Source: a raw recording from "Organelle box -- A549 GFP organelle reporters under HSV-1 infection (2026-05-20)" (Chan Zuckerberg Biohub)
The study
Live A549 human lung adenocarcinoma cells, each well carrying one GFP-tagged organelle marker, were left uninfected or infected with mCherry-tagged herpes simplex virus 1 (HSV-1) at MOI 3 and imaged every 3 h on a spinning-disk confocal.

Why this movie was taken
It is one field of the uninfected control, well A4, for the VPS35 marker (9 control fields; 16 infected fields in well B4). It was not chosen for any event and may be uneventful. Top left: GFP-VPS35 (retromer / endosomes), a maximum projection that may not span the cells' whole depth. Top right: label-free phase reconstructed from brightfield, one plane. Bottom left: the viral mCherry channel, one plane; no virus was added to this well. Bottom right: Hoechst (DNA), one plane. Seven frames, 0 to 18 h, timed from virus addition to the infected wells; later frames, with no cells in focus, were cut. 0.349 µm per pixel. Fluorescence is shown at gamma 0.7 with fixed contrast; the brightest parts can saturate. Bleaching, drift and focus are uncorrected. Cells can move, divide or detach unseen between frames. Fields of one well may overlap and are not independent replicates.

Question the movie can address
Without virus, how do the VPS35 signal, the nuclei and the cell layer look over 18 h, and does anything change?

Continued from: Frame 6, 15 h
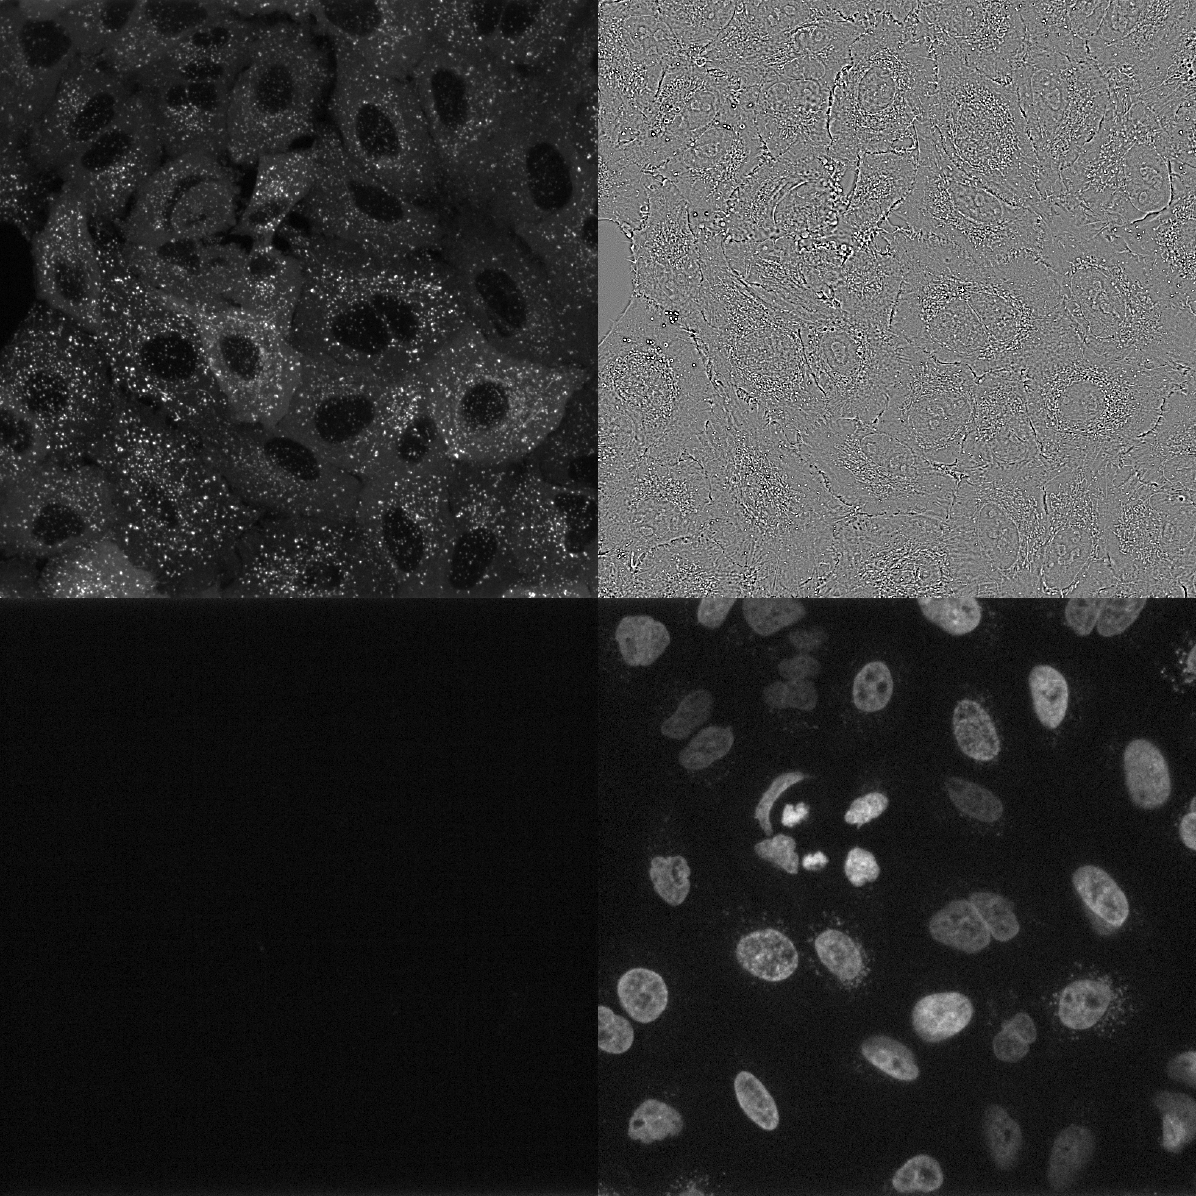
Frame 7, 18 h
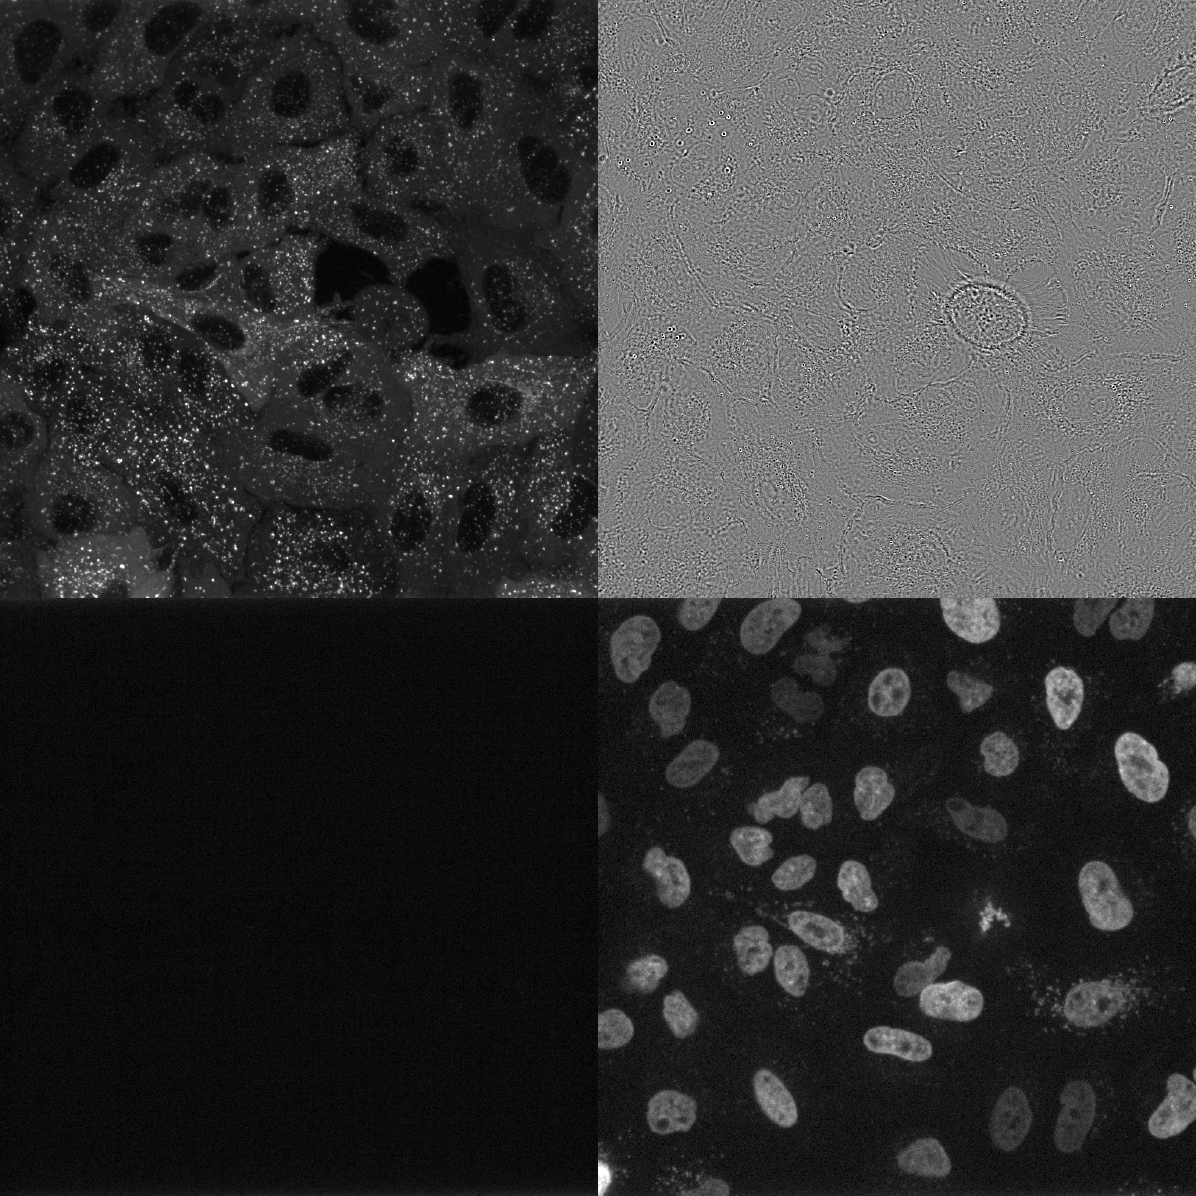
The uninfected cells are cycling actively. All six central Hoechst bodies now have decondensed, interphase-like chromatin, so the condensed masses I considered possibly dying were more probably late mitotic. Several nuclei remain unequal or lobed, so some abnormal segregation is still plausible. Elsewhere, three single nuclei appear to have been replaced by pairs of smaller ones, suggesting divisions completed unseen within 3 h.

Where a dim touching nuclear pair lay, a cell has rounded with irregular condensed chromosomes, probably in prometaphase. Tetraploid cells can divide on bipolar or multipolar spindles [PMC3208627], and a single figure would fit a binucleate cell sharing one spindle. However, the in-plane Hoechst signal is only about a third of the pair's at 15 h, so most chromosomes are probably outside the plane. VPS35 haze no longer spares a nucleus there. Its bright puncta are sparser than around the earlier nuclear pair but near the field's typical interphase density, so loss of retromer from endosomes is not shown. Retraction fibres cross new openings as the cell pulls inward.

The small cell with the two-lobed nucleus has probably crawled on past the strong-VPS35 cell; a similar dim nucleus now lies about 40 µm from its 15 h place. The older lateral gap has closed. Interphase VPS35 puncta remain dispersed and mCherry shows no infection-like signal, so division, nuclear abnormality and transient gaps need no virus.

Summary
These uninfected A549 cells kept a dispersed retromer-endosome network while migrating, growing and dividing. VPS35 cycles between cytosol and endosomes, where retromer is known to recycle cargo away from lysosomes; GFP-VPS35 showed a cytoplasmic haze and puncta throughout. From 0 to 6 h, cells crawled and spread into gaps, with lamellae advancing and sometimes retracting. At 9 h, two cells held condensed mitotic chromosomes and two more rounded cells had lost their nuclear outline; rounding left attachment fibres and clefts. By 12 h these regions had respread with interphase nuclei and no condensed figures. At 15 h, six Hoechst bodies in three facing pairs replaced three central nuclei, and by 18 h all had decondensed, which favours late mitosis over death. A cell that had carried a dim touching nuclear pair then rounded with one irregular chromosome mass, opening transient clefts. Visible nuclear bodies rose from roughly 36 to 50, mostly after 12 h, through division, nuclear fragmentation and probably some movement into view.

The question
Partly answered. Without virus, interphase VPS35 stayed on dispersed puncta from 0 to 18 h: detected puncta stayed at about 67 to 74 per 1,000 µm² of cell area, median cytoplasmic signal was nearly constant, and no sheet-wide clustering or loss appeared, although haze differed between cells. In mitotic cells the haze no longer spared a nucleus (9 and 18 h), but puncta density was not consistently lower. Most nuclei kept interphase chromatin; lobed or multiple nuclei occurred throughout, and also in a second control field. Cell cover rose from about 72% to 99% (0 to 15 h), with new mitotic openings at 18 h. mCherry never filled a cell, although a few very faint granules appeared from 6 h. One field, 3 h gaps, single-plane Hoechst and uncorrected focus or bleaching limit rates, lineages and intensity trends.

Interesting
1. The cells with the strongest VPS35 haze also carry perinuclear Hoechst specks, and two trackable ones show no division over 18 h. Specks rose at first but then fluctuated, so steady dye accumulation is not shown. These two cells also hold faint mCherry-channel granules, so autofluorescent lysosomal material is an alternative to Hoechst uptake. High GFP-VPS35 might alter endolysosomes, or slow-cycling cells might accumulate such material. Low confidence: few cells, and at least one dimmer cell has specks. Test with LAMP1 or LysoTracker, unstained cells, graded expression, a GFP-only control and EdU.

2. Two touching nuclear pairs had different fates. One, dim and present from 3 to 15 h, gave way to one chromosome figure at 18 h, with most chromatin probably out of plane. The other, with its round neighbour, gave three facing pairs at different stages of decondensation, which fits separate bipolar divisions better than one multipolar division. Low confidence for lineage and for binucleate division; moderate that some nuclei elsewhere became multilobed after mitosis. Hoechst and light exposure could contribute. Test with a membrane marker, labelled tubulin and H2B imaged every few minutes, and unstained, low-light controls.

3. VPS35 puncta do not behave uniformly in rounded cells: one 9 h mitosis had about a quarter of the typical interphase density, while an oval, probably mitotic neighbour and the 18 h cell were at or above it. Puncta outside the projection could explain the sparse case. Low confidence of any mitotic loss. Test with full-depth stacks and an independent endosome marker through mitosis.

